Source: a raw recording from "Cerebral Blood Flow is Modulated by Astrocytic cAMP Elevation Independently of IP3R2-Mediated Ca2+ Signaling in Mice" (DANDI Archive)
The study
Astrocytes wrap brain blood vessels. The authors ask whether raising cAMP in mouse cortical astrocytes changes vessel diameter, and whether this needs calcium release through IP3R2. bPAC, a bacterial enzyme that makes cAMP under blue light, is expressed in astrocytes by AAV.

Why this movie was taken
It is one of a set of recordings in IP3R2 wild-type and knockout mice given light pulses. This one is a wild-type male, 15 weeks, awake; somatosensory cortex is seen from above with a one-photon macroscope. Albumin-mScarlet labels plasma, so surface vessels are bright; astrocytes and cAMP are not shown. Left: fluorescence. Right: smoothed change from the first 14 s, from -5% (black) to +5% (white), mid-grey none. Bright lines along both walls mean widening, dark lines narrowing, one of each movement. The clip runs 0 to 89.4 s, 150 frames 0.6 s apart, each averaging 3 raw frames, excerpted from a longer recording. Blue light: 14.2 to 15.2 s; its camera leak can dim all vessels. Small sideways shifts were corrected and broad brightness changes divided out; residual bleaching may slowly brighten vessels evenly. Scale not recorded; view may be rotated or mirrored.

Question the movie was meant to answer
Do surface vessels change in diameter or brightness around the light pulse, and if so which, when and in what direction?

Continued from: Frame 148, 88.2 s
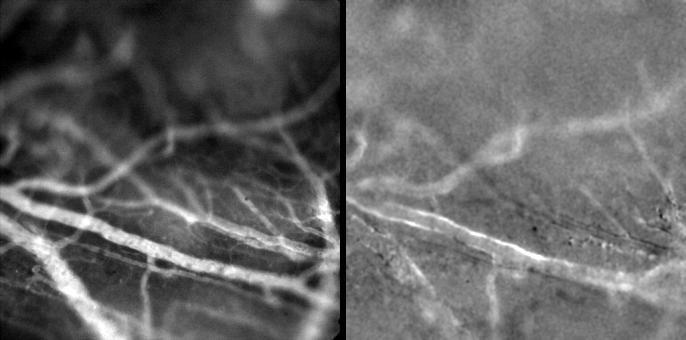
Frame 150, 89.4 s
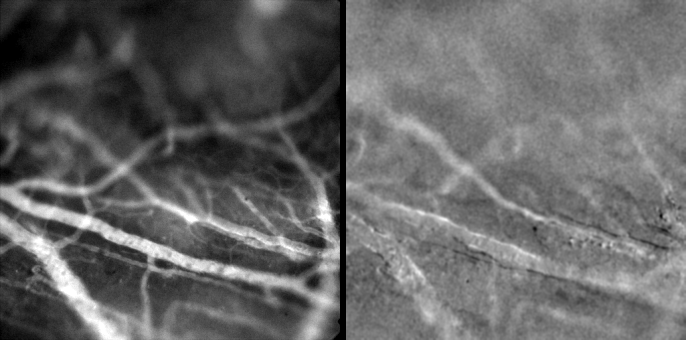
The suspected arterial tree relaxes from its last dilation as the oblique vessel fills, about 74 s after the light. By 88.8 s the small branch and most of the winding vessel have faded and the trunk has lost most of its bright lower wall, while the oblique vessel already brightens across its upstream width. By 89.4 s this brightening is stronger and reaches farther along. The trunk is still nearly 3% wider than its mean, with its upper wall bright but weaker, opposite a partly dark lower edge, so some tissue shift is mixed in.

The repeated handover fits a vein refilling, or carrying more plasma, as arteries shrink. A short stretch of the winding vessel beside the crossing stays bright, perhaps holding plasma-rich blood or an overlapping venous side branch.

This clip shows recurrent joint swings, probably from arousal, movement or vasomotion, starting before the pulse. From about 54 s the dilations became larger, but the trunk fell back to its baseline width or below between bouts, so a held light response is not resolved, and one recording cannot exclude a small or slow one.

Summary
Surface arteries feed this cortex and veins drain it; arterial smooth muscle sets calibre, and astrocytes, unseen here, could influence that muscle after bPAC raises their cAMP. Albumin-mScarlet shows only plasma, so vessel identities are inferred. The trunk, winding vessel and small branch, a probable arterial tree, swung together before any light: the trunk's width ranged from 4% below its mean (7.8 s) to nearly 7% above it (10.2 s). During the pulse (14.4 to 15.0 s) it was about 3% narrow, then from 16.2 to 17.4 s 4 to 5% wide. Quieter seconds followed, with narrowings at 30.0 and 33.6 s and dilations at 36.0 to 37.2 and 42.0 s. From about 54 s the dilations grew, to 8 to 11% at 56.4, 59.4, 69.6, 78.6 and 84.6 s and 5% at 88.2 s, each ending within seconds. The oblique vessel, probably a vein, often changed oppositely, as at 33.0 and 89.4 s. Arousal, movement or vasomotion probably drove the swings; tissue shift contributed to one-sided edges.

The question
The movie answers partly. Vessels change around the pulse, first in the narrowing and then in the widening direction, but both changes lie within the spontaneous range before the light. Light leak lowered vessel contrast by nearly 3% at 14.4 s, so part of the darkening is not vascular. The later dilations do exceed the baseline range and the trunk averages about 3% wider after 54 s, but it returns to or below its resting width at 64.2, 75.0 and 86.4 s, so no new calibre is held and a slow drift may add to the average. Other recordings help little in assigning a cause: a brief widening at 15.6 to 16.2 s also appears in this mouse's other recording (14 to 19% in one vessel) and in one knockout (3 to 6%), but is not obvious in three other wild types. If the light evoked it, IP3R2 is not strictly needed, and a startle would serve as well as cAMP. That knockout also shows late dilations of up to 9%. Unstimulated and bPAC-free controls are needed.

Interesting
First, the suspected arteries and oblique vessel repeatedly oppose each other (33.0, 69.0 to 72.0, 88.2 to 89.4 s). This could mean veins fill as arteries shrink, within a fixed cranial volume. I am moderately sure of the pattern, not the cause; at 27.0 and 84.6 s both are bright. Flow direction and vessel labelling would test it.

Second, tree-wide dilations can rise and collapse within 1.2 s each (40.8 to 43.2 s). Pial arteries in awake mice can dilate to a peak within 1.3 to 2 s of a stimulus (PMC7481125), so the rise is fast but plausible for muscle; the equally fast fall is harder to explain by tone alone, and movement or a pressure surge may contribute. I am fairly sure of the speed. Full-rate frames with heartbeat, breathing, pupil and motion records would separate them.

Third, the looping vessel tends to be dim at arterial peaks and bright in narrowings (33.0, 64.2, 87.0 s), with exceptions such as 37.2 s, and its bright stretch often travels along it in about 0.6 s. Passing plasma-rich blood with fewer red cells, timed loosely by the arterial cycle, might explain this, but focus changes remain possible, so confidence is low. Two-photon line scans with labelled red cells would distinguish them.

